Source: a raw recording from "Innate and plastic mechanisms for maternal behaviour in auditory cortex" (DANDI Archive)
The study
Virgin female mice can learn to retrieve isolated pups while co-housed with a mother and litter. The authors imaged calcium in excitatory or inhibitory auditory cortex neurons during pure tones, pup calls and tempo-morphed calls, at stages from before co-housing to after first retrieval, to ask how much call sensitivity is innate and how experience and oxytocin shape it.

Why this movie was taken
It is one of many recordings, not chosen for its content. Mouse NV25 (C57BL/6), a co-housed virgin tested for retrieval every 12 h, was imaged in vivo 24 h before her first retrieval while half-octave-step pure tones played; sound times are not stored. Two-photon imaging of a calcium indicator (type not recorded) in inhibitory neurons; cells brighten as calcium rises with firing. One grey panel, fixed contrast, scale not recorded, possibly rotated or mirrored. The clip covers raw frames 1209-1442 of 1450, 0 to 59.14 s, about 0.26 s per frame. A 3-frame running mean (0.8 s) and slight spatial smoothing blur fast changes; motion and bleaching are uncorrected, so shifts or focus changes can mimic signals.

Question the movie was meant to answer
Do inhibitory auditory cortex neurons change in brightness while tones are played, and if so, which cells, when and how strongly?

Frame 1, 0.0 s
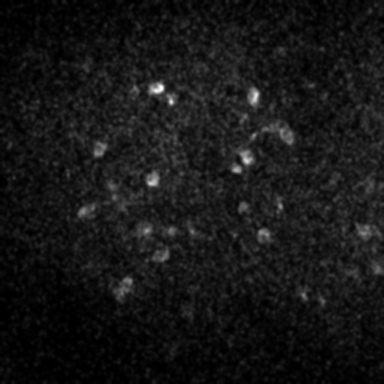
Inhibitory interneurons, the GABA-releasing minority of auditory cortex cells, carry the calcium indicator here, so the dark space between them is not empty: it is packed with unlabelled excitatory neurons, glia, vessels and fine neurites. About twenty labelled somata lie scattered through the plane, as expected for a sparse class. In auditory cortex generally, tones drive thalamic and local excitatory input onto interneurons; their spikes open voltage-gated calcium channels, and the indicator brightens, outlasting the spikes. Their GABA then limits how long and how broadly excitatory cells respond. The recording probes which interneurons respond to tones in a virgin a day before she first retrieves, when co-housing may already be reshaping inhibition.

At this moment the cells differ widely in brightness. A few compact somata shine strongly, including two close pairs, while others barely exceed the background. Several, such as the cell below the brighter pair in the close-up, show a rim around a dimmer centre, consistent with indicator kept out of the nucleus. One neuron appears to extend a curved process, probably a dendrite, toward that pair. A single frame cannot separate high calcium from strong expression or better focus, so this is only the baseline for judging later changes.

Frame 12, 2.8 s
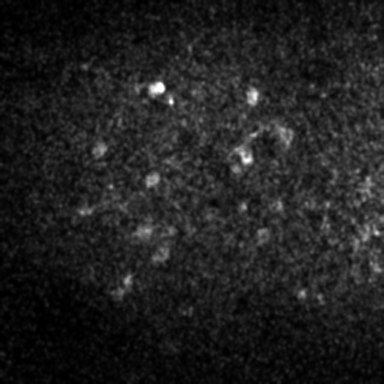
The fine processes of the inhibitory network probably become active together at the end of this interval. Between 2.3 and 2.8 s the signal between the somata climbs by nearly half, most steeply in the tissue beside the right-hand cells. This space evidently holds labelled interneuron dendrites and axons too, and synchronous input, perhaps from a tone, could raise their calcium within half a second.

Some somata rise with it: the larger cell of the central pair and the right-hand upper neuron each gain about 30% by 2.8 s. Earlier, the smaller cell of the central pair brightens by 0.5-1.0 s, then fades, as a brief firing burst would do.

The isolated ring-shaped cell and several others dim first, near 2.3 s, as the tissue jogs sideways by a small fraction of a soma width. A brief focal shift explains that dip better than a change in firing, but a jog this small would hardly light up the neuropil across the plane. If the glow decays while outlines stay steady, calcium becomes the firmer explanation.

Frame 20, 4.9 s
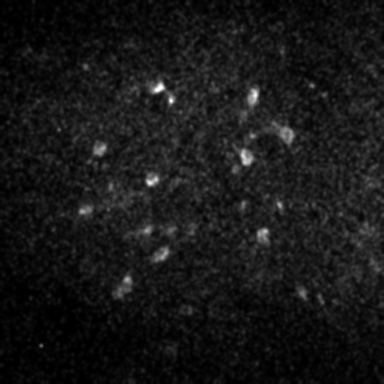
Calcium in the interneuron neurites peaks near 3.1 s, about 60% above its earlier level, and is back to baseline by 4.9 s. The signal halves in well under a second, as expected when calcium pumps and exchangers clear a shared rise and the indicator releases its calcium. The fading tissue at the right edge looks briefly like fine branches, supporting labelled neurites as part of its source.

Somata share the response. The larger central cell peaks near 3.3 s and the right-hand upper neuron near 3.1 s, each more than half above its level at 2.3 s, and both decay within about a second. They gain several times more signal than the tissue around them, so stray neuropil light is not enough to explain them.

The rimmed neuron at the far end of the curved process already shows its dark nucleus at 3.1-3.3 s, while the glow is at its peak, so the test set earlier favours calcium. The curved process is brightest at 3.1-3.8 s and can be followed past the larger central cell. It is probably a passing dendrite that gains calcium and then clears it.

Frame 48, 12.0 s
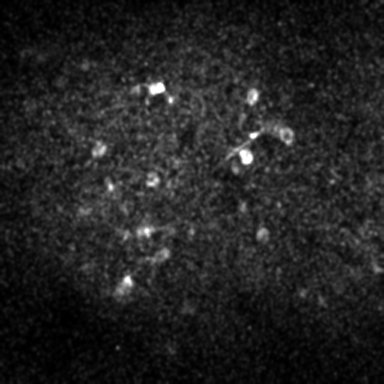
A subset of interneurons and their neurites probably becomes active together between 11.3 and 12.0 s, after about six seconds in which somata mostly flicker around baseline. The larger cell of the central pair goes from an uneven rim to a bright, filled body, gaining about 80%, the brightest neuron of the upper pair gains a third, and two lower-left cells rise by about 75-120%. The left-hand neuropil rises by some 80% while the right-hand tissue barely changes, so the active inputs are local to one side. Tone-driven or state-linked excitation could recruit such a group, but no sound time is available to test this.

The passing dendrite reappears faintly by 9.7 s, then shines past the central soma, with a bright swelling along it. This supports its being a passing process and might reflect dendritic calcium entry.

The isolated central ring cell rises only slightly, and the rounded cell below the pair hardly changes. Such selective recruitment fits firing better than a focal shift, which would be unlikely to double some somata while leaving their neighbours and the rimmed neuron's outline in place.

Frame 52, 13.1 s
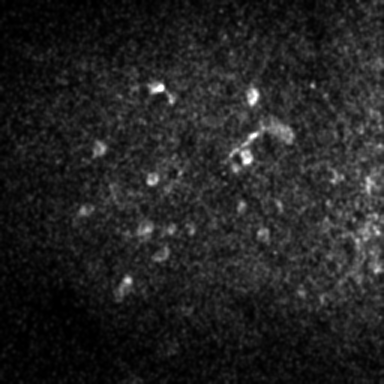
A second group of interneuron neurites becomes active just as the first response fades. From 12.5 to 13.1 s the right-hand neuropil roughly doubles over its resting level and fine branched neurites emerge there, while the left-hand neuropil falls nearly to baseline. The two glows peak only 1.1 s apart on opposite sides of the plane, so they probably report different inputs. The second recalls the glow at 3.1 s in both place and speed.

The larger central cell dims and becomes uneven, as calcium clearance would allow after its rise at 12.0 s, but it is still well above its earlier level. The swelling on the curved dendrite stays bright, and the right-hand upper neuron rises by about a third or more.

A small movement is mixed in. The tissue jogs slightly at 12.3 s, and by 12.5-13.1 s the neuron at the far end of the curved dendrite loses its dark nucleus and merges with a broad band leading into the dendrite. That suggests that this neuron is its source. A brief focal change can explain this one cell's outline, but not a wave that brightens one side as the other fades.

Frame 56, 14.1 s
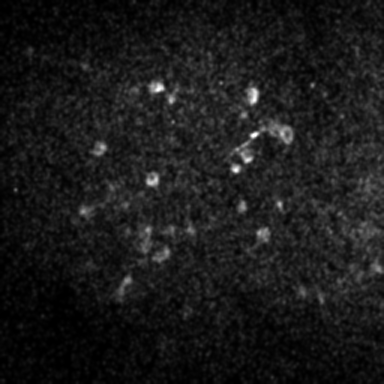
The interneuron neurites clear the calcium of the second response within about a second. The neuropil falls from its peak at 13.1 s to near baseline by 14.1 s, as the branched neurites beside the right-hand cells fade. The dendrite's swelling outlasts them, still more than double its earlier brightness at 14.1 s, as a site of strong or lingering calcium entry would.

Within the central pair the cells part ways. The smaller cell began to rise as the second glow began at 12.8 s, becomes a compact bright body by 13.6 s and stays bright, so it may have been recruited by that second input and may keep firing. The larger cell, which led the response at 12.0 s, keeps falling and retains a bright lower edge. Different firing fits these separate start times, although a depth change could add to it.

The neuron at the far end of the curved dendrite steadily regains its rim and dark nucleus, so a small focal change is also reversing. A grey patch now separates this soma from the dendrite. It may be a thick proximal dendrite or a second, out-of-focus soma, so the dendrite's source is uncertain.

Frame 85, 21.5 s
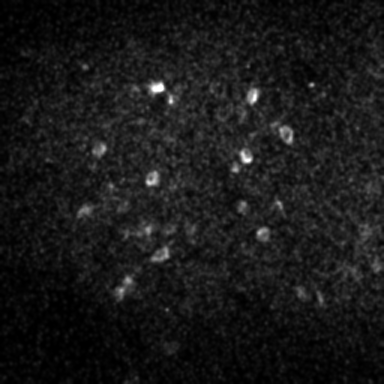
The interneurons are mostly quiet over these seven seconds, with at most a weak group rise near 16 s. The neuropil then gains only about 15%, while the small soma below the central pair and two lower-left somata rise by a third or more over about a second. Weak firing could do this, but the slow, partial change leaves room for drift of the imaged plane.

The passing dendrite loses its bright swelling by 15.4 s, thins at 16.6 s and is almost gone by 21.5 s, while the rimmed soma keeps its dark nucleus. Falling dendritic calcium explains the early loss, and a sloping process leaving the plane may add to the later one. The grey patch fades roughly along with it, which favours a thick proximal dendrite over a second soma.

The smaller central cell stays raised until about 19 s and then drops as the tissue jogs slightly near 19.5 s. No neuropil glow accompanies that jog, which shows that movement of this size does not by itself produce one. The brightest upper neuron stays bright throughout, which could mean strong expression or steady firing.

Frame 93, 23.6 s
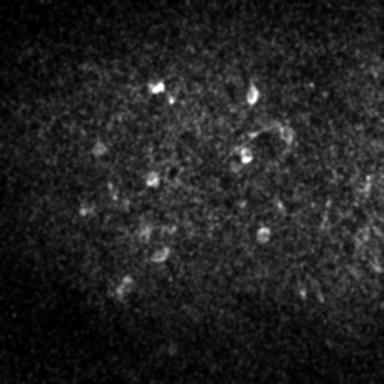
The interneuron network responds again, after a brief focal change that comes just before. The rimmed neuron dims and its dark nucleus fills in by 22.5-22.8 s, while the neuropil is still flat, so the plane has probably left mid-soma for a moment. Then, from 22.8 to 23.6 s, the neuropil rises by half, fine branches appear beside the right-hand cells, and the rim returns as the glow climbs. The order separates the two: the shift comes first, and the glow builds as focus recovers.

Several somata rise with it. The right-hand upper neuron gains about 50%, the rounded cell below the central pair gains nearly 70%, and the larger central cell a quarter. The smaller central cell and the isolated ring cell change less, so recruitment is selective.

The curved dendrite and its swelling brighten almost threefold and run as a nearly unbroken arc to the rimmed soma, which again favours that neuron as its source. Small dark gaps beside the isolated ring cell, probably unlabelled cell bodies or vessels, suggest that the glow comes from labelled neuropil.

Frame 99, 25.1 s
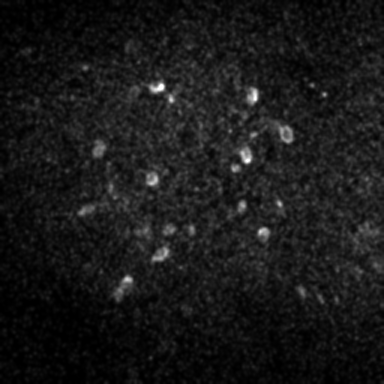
The interneuron network clears its calcium after the response at 23.6 s. The neuropil falls by half within about 0.7 s and is near baseline by 25.1 s, as the fine branches beside the right-hand cells, still sharp at 23.8 s, are nearly gone by 24.3 s. The rounded cell below the central pair peaks near 23.8 s and drops quickly, much as the neuropil does.

Two lower-left somata behave differently. They keep rising while the glow falls, peaking near 24.3 and 24.8 s at well above their earlier level, so they may fire later or for longer than their neighbours. The smaller central cell and the small soma below it also condense and brighten slowly, which late recruitment or a small change of depth could both produce. The rimmed neuron shows a clear dark nucleus from 24.6 s, so some refocusing is likely.

The curved dendrite disappears in sequence: its far stretch past the larger central cell is clear at 23.8 s and lost by about 24.6 s, leaving a bright swelling and a grey patch against the rimmed soma. Calcium clearing first from the thin far stretch would look like this, as would a sloping dendrite leaving the plane.

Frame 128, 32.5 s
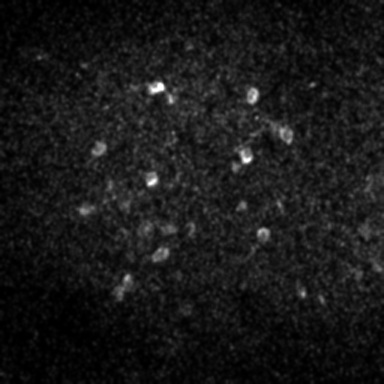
The interneuron network responds again near 28.7 s, and the rounded cell below the central pair is its strongest soma. It dims slightly by 27.6 s, then doubles in brightness by 28.9 s, keeping a dark centre at first, and declines over about two seconds. That is slower than the neuropil's fall and fits calcium building up and clearing in a cell that fired strongly. It also rose at 23.6 s, so it was recruited twice. The right-hand upper neuron gains about 60% and returns to baseline within a second. The curved dendrite and its swelling brighten threefold, and the branched neurites return beside the right-hand cells.

The glow has faded by 29.7 s, yet the rimmed neuron's dark nucleus stays filled until about 31 s, and the tissue jogs slightly near 29.5 s. The plane therefore seems shifted after the glow has gone, which makes calcium clearance, rather than refocusing, the better explanation for the glow's decay.

The isolated ring cell brightens slightly by 32.0-32.5 s, mostly along its lower edge, so later frames must separate firing from focus.

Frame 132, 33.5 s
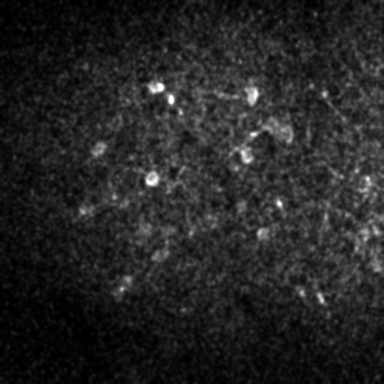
The interneuron network begins its strongest response so far, with a different set of somata in the lead. From 33.0 to 33.5 s the neuropil climbs by about 70%, fine neurites emerge beside the right-hand cells, and the curved dendrite and its swelling brighten.

The isolated ring cell dims until about 33.0-33.3 s, then gains more than half of its brightness in a quarter of a second around its whole rim, with the nucleus still dark. Calcium entering the cytoplasm during a spike burst would do this. A narrow body beside the rounded cell and a thin body in the right-hand tissue brighten at the same moment. The rounded cell itself rises only modestly this time, so this input favours other neurons. The right-hand upper neuron fills in and shows a thin process, probably a dendrite lit by its own calcium.

The rimmed neuron blurs into the grey dendritic base, so bright dendrites near the plane or a small focal change may hide its nucleus. The responses near 23.6, 28.7 and 33.5 s begin about 5 s apart, and the two earlier glows of this kind were about 10 s apart, which points to tones or to a startle that each tone evokes, but without sound times this is a guess.

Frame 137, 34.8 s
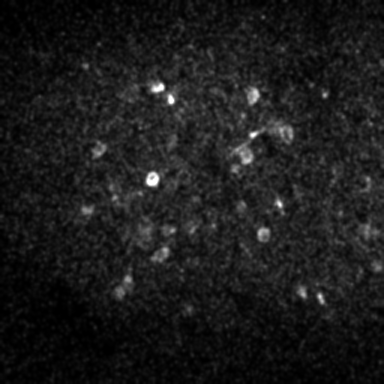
The isolated ring cell probably fires a burst here, and at least three other bodies peak with it. It rises to more than double its resting brightness near 34.1 s, and thin processes, probably its dendrites, light up beside it at 33.8-34.3 s. Its dark centre vanishes at the peak, perhaps because light from the intense cytoplasm spills across it, then returns by 34.8 s. The smaller cell of the upper pair also doubles, and the narrow body near the rounded cell and the thin body in the right-hand tissue reach two and a half to more than three times their usual level.

The neuropil peaks at about twice its baseline at 33.8-34.1 s and is nearly gone by 34.8 s. The four bodies fall more slowly, halving in roughly 0.8-1.0 s, as slow calcium clearance from somata would allow. Other cells beside them, such as the larger central cell and the brightest upper neuron, change little, so this is selective firing rather than a whole plane coming into focus. A tone is the likely trigger but is not shown.

The curved dendrite's swelling also outlasts the glow, so some dendritic calcium remains. The rimmed neuron recovers its nucleus meanwhile.

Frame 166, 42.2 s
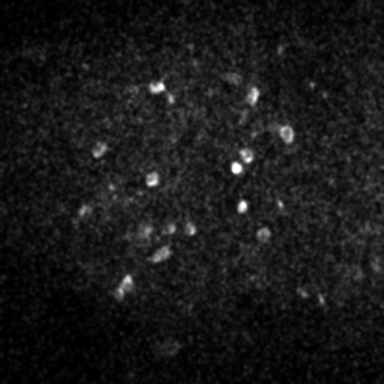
A new group of interneurons fires together around 38.4-39.7 s. The smaller central cell and the small soma below it start to brighten by 37.4 s, then climb steeply from 38.4 s to more than three times their earlier level by 39.2 s. Three lower-left somata, a body in the right-hand tissue and a faint soma at the lower edge double or more, and the rimmed neuron gains about half while keeping its dark nucleus. A neuropil glow of about 55% accompanies the peak, strongest on the right.

The lower-left somata decline by 41.0 s, as calcium clearance would allow, while the smaller central cell and the soma below stay bright for seconds, which suggests continued firing. The dendrite's swelling does not respond, although it rose in every earlier glow. Its soma may thus not be the rimmed neuron.

The isolated ring cell is back to its resting level by 36.1 s and does not join, perhaps reflecting different tuning. This glow again follows the last by 5 s. A weaker rise at 41.5 s falls between the beats: the left-hand neuropil, the brightest upper neuron and a lower-left soma brighten, so some activity is spontaneous or state-linked.

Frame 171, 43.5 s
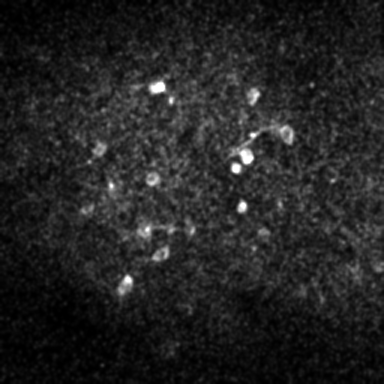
A group led by the larger central cell and the brightest upper neuron gains calcium here. Little changes until 42.8 s; then, within about 0.7 s, the larger central cell gains some 80% and goes from a rim with a dark centre to an intensely bright, filled body, and the upper neuron gains more than half. A lower-left soma nearly doubles and another rises by 40%, while a thin neurite links small lower-left somata. The left-hand neuropil rises twice as much as the right. Spiking in a connected or commonly driven set would do this.

Much the same cells and the same side of the neuropil rose at 12.0 s, so this looks like a recurring ensemble. The isolated ring cell gains little and the rounded cell below the pair stays flat, so the rise is selective. The rimmed neuron keeps its dark nucleus, which argues against a large focal shift.

The curved dendrite returns with its swelling and reaches the rimmed neuron, favouring a physical join although the two did not brighten together at 39 s. The peak comes about 10 s after the one at 33.8 s, but its rise starts about half a second ahead of the 5 s beat, as the event at 12.0 s also did not fit it. Spontaneous or state-linked drive is therefore likelier than a tone.

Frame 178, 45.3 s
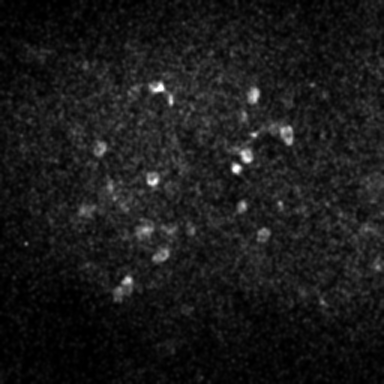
Calcium clears from the ensemble that was active at 43.5 s. The larger central cell loses most of its gain by 44.5 s, going from a filled body to a rim with a dark centre and a bright lower edge, and the neuropil glow and the brightest upper neuron fall over the same second. Clearance would unmask a nucleus hidden by intense cytoplasm. The curved dendrite thins as its grey base reappears. The rounded cell below the pair holds its brightness while its outline becomes clearer, which may be no more than the neuropil fading around it, though a slight focal change is possible.

A weak echo follows near 45.1 s: the left-hand neuropil and two lower-left somata rise by roughly 15%, while the right-hand tissue does not. The same side was active at 43.5 s, so the ensemble may fire again briefly.

The small soma below the pair dims sharply by 44.5 s, yet the smaller central cell stays bright. These two rose together at 38-40 s, so they now separate, most simply through different firing.

The isolated ring cell changes by under a tenth after 44.5 s, mostly along its lower edge, which is within its usual flicker.

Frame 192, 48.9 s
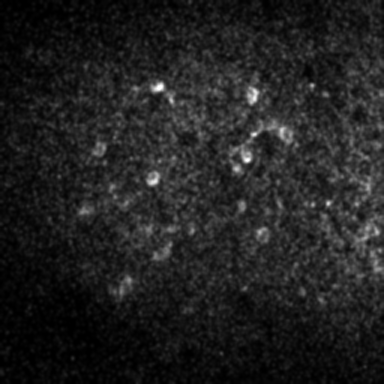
The interneurons show two separate events here, one before and one at the end. Near 46.6-46.9 s the brightest upper neuron gains about a third, with the left-hand ring-shaped soma and a lower-left soma, the curved dendrite and its far stretch. Much of this group was active at 43.5 s, so the ensemble may be firing again, more weakly and away from the 5 s beat.

From 47.4 to 48.1 s many somata dim, especially at lower left, while the tissue jogs and settles in a slightly different place. No glow comes with this dip, so a small change of plane explains it better than reduced firing.

Then, between 48.4 and 48.9 s, the neuropil rises by half, and fine branches and bright neurite spots emerge beside the right-hand cells. The larger central cell brightens with it. This is the right-sided pattern of the earlier glows and falls on the 5 s beat, three intervals after 33.8 s, so a tone-locked response is likely.

The smaller central cell loses much of its remaining brightness by 46.3 s, as calcium clearance after its rise at 39 s would allow. The isolated ring cell stays near its resting level, showing no new burst.

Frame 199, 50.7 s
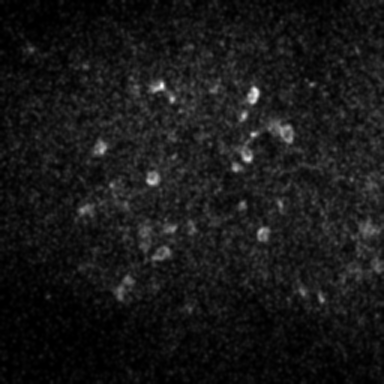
The interneuron network completes its response, with the neuropil peaking near 49.2 s at about 60% above baseline and clearing by 50.4 s. The dendrite shines as a straight process past the larger central cell at 49.2-49.4 s, and that cell gains about half before falling back. The rounded cell below the pair rises by some 60% to a peak near 49.7 s, its third clear recruitment after 23.6 and 28.7 s. The isolated ring cell gains about a quarter, far short of its burst at 34 s.

Beside the right-hand cells, the branched neurites fade from 49.4 s and uncover a diffuse patch, perhaps an out-of-focus soma, that was also visible at the start of the clip. It need not mean a new depth. The rimmed neuron merges with its grey base by 49.2-49.4 s and regains its dark nucleus by 50.2 s, which bright dendritic base, a small focal change, or both could cause.

A small elongated body near the right-hand upper neuron appears after 49.7 s and more than doubles by 50.4 s, then fades within a second, after the glow has gone. It could be a dendrite segment or small soma firing late, or one that passes through focus.

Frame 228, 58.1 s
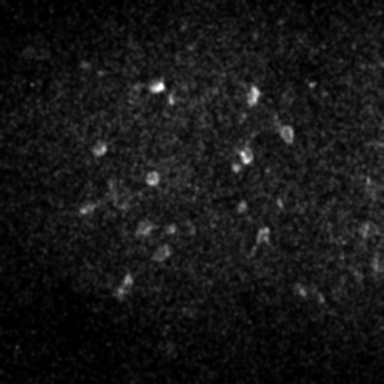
The larger central interneuron probably has a modest, sustained calcium rise in an otherwise quiet stretch. It brightens by 52.0-53.3 s, stays bright with a dark centre through 56.8 s, and dims by 58.1 s. Steady firing could do this, and the rimmed neuron mostly keeps its nucleus meanwhile. Yet the central cell's bright side changes, so depth may contribute. The dendrite's swelling is back to its resting level by 52.0 s, as calcium clearance after the glow would allow.

A lower-left soma rises by well over half around 53.3-54.0 s, and the smaller central cell and the small soma below brighten by about a third around 56.8 s. These are small, scattered changes that firing or drift could explain.

No neuropil glow appears near 54 s, where the 5 s beat predicts one; the signal there changes by less than a tenth. The beats near 8 and 18 s were also empty, so some tones may simply fail to drive this patch of cortex.

By 58.1 s the rounded cell below the pair opens into an arch with a descending process, probably a dendrite, which marks a new depth rather than firing. The isolated ring cell shows no new burst.

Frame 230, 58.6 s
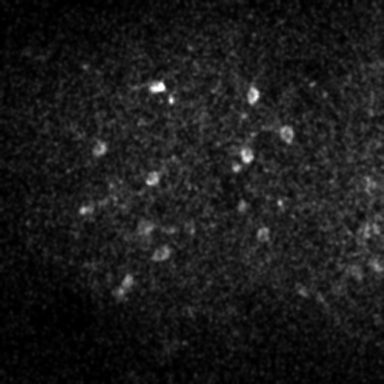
The interneuron neurites begin another calcium rise at 58.6 s, with a small change of focus just before it. The neuropil goes from slightly below baseline at 58.1-58.4 s to about 15% above it, led by the right-hand tissue, which gains about a third. The larger central cell and the smaller cell of the upper pair also start upward. The rimmed neuron keeps its dark nucleus, so loss of focus does not explain the rise, and it comes five seconds after the empty beat near 54 s and ten after the last glow, as tone-locked drive would predict.

The rounded cell below the pair closes from an arch into a small ring by 58.6 s and loses its descending process. A dendrite does not retract and a soma does not reshape in half a second, so this is a slightly different slice through the same neuron.

The rimmed neuron shows a short second process at 58.1-58.4 s, pointing away from the central pair. It is lost by 58.6 s, as a faint stretch of the curved dendrite meets the soma, so this neuron probably has at least two dendrites leaving at different depths. The isolated ring cell only redistributes brightness toward its lower edge.

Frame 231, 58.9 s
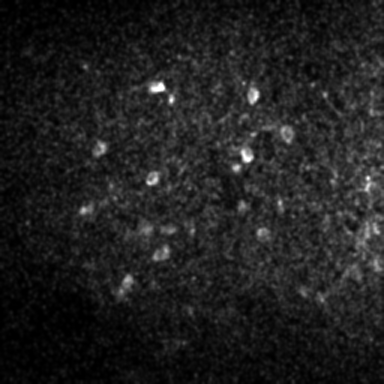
The interneuron network rises into a full response at 58.9 s. The neuropil reaches 40% above baseline, and the right-hand tissue nearly doubles from its level at 58.1 s. Fine neurites sharpen within a quarter of a second: a forked process and branched stretches beside the right-hand cells, and a thin, straight process ending in a bright bead nearby. Neurites cannot grow this fast, so they have most likely brightened with calcium, as many somata are doing at the same time.

The larger central cell has gained about a third since 58.1 s, mostly as a bright crescent along one side, and the smaller central cell and the smaller cell of the upper pair are up by some 40%. The thin body in the right-hand tissue, which fired with the ring cell at 34 s, rises by more than half in this one step. The curved dendrite and its swelling strengthen, while the rimmed neuron keeps its dark nucleus. The isolated ring cell's rim sharpens and gains a little, well short of its 34 s peak.

This response follows the one near 49 s by 10 s, which fits the 5 s beat with the step near 54 s left empty.

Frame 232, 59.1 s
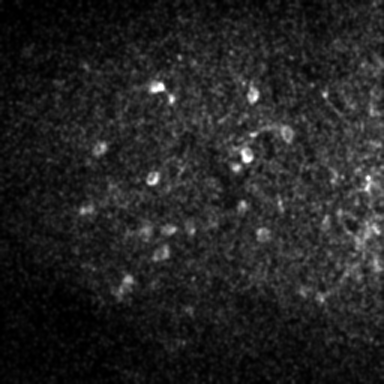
The interneuron response is still growing when the clip ends. Between 58.9 and 59.1 s the neuropil climbs from 40% to about 56% above baseline, and the right-hand tissue reaches its highest level of the clip, so neither the peak nor the decay is recorded.

Most somata rise together. The larger central cell gains a further 8%, making almost 45% since 58.4 s, and the smaller central cell, the small soma below it, the smaller cell of the upper pair and a lower-left soma each end about half or more above their level at 58.4 s. The thin body in the right-hand tissue has doubled. The isolated ring cell gains only about a quarter. This breadth, on the 5 s beat and with the rimmed neuron's dark nucleus in place, fits shared drive better than a change of plane.

The curved dendrite becomes a nearly continuous arc from its swelling to the rimmed neuron within a quarter of a second, and a faint far stretch shows near the larger central cell. The direct join supports that neuron as its source, but its soma hardly brightens as the swelling gains half, so dendritic calcium may be entering locally, or the dendrite may belong to another cell.

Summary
Inhibitory interneurons in auditory cortex are excited by thalamic and local inputs. Their spikes let in calcium, which brightens the indicator, and the GABA they release limits excitatory responses. About twenty labelled somata lie among unlabelled cells here, with labelled neurites between them.

The neurites and different sets of somata repeatedly lit up together, with neuropil peaks near 3.1, 13.1, 23.6, 28.7, 33.8, 38.9 and 49.2 s and a rise still growing at 59.1 s. Each rose in about half a second and halved in 0.5-0.8 s, and the neuropil gained 50-100%, usually most on the right-hand side. Another ensemble, led by the larger central cell, the brightest upper neuron and lower-left somata, with mainly left-hand neuropil, was active at 12.0 and 43.5 s and more weakly near 41.5 and 46.6 s.

Calcium explains this better than movement. Sideways movement stayed under a tenth of a soma width, and comparable jogs at 19.5 and 47.4 s brought no glow. Small focal changes did occur, and they probably explain the rimmed neuron's lost nucleus at times and several brief dips.

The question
Yes, interneurons change in brightness, and most of the larger events are probably locked to tones. Eight of the twelve steps of a 5.1 s (20-frame) beat, near 2.6, 12.8, 23.0, 28.2, 33.3, 38.4, 48.6 and 58.9 s, carry a rise that peaks about half a second later. The same beat, at the same phase from the start of the recording, appears in another tone recording from this mouse and in one of excitatory cells from a second mouse. Two pup-call recordings lack it, and a tone recording of inhibitory cells from a third mouse did not show it clearly. Sound times are not stored, so this remains indirect.

The responders differ by event. At 28.9 s the rounded cell below the central pair doubled and the right-hand upper neuron gained 60%. At 34.1 s the isolated ring cell and the smaller upper cell doubled, and two small bodies rose two and a half to more than three times. At 39.2 s the smaller central cell and the small soma below it rose more than threefold, with lower-left somata doubling or more. Steps near 8, 18 and 54 s were empty. The events at 12.0, 41.5, 43.5 and 46.6 s do not fit the beat and are more likely spontaneous or state-linked. These sizes include some surrounding neuropil signal.

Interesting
1. Successive beats recruit different cells. They may be tuned to different tones, as neighbouring auditory cortex neurons often are (PMC7269667). I am fairly sure of the selectivity and unsure of the tuning, since each tone is unknown and few repeats are seen. Tone identities and repeats in randomised order would test it.

2. Tones may act partly through movement. Pure tones can evoke small whisker and body twitches in mice that accompany activity in auditory cortex (PMC13326863). Face video, pupil size and a calcium-independent reference fluorophore would separate hearing, arousal and motion.

3. The curved dendrite joins the rimmed neuron in several frames, yet at 39 s that soma brightened by about half while the dendrite's swelling did not, and at 34 s the swelling roughly doubled or more with little somatic change. The dendrite may handle calcium locally, or belong to another cell. A z-stack and fast dendritic imaging would test both.

4. The left-sided ensemble recurs with the same members off the beat. It may be a locally connected or commonly modulated group. Recording in silence, with subtype staining, would test this.

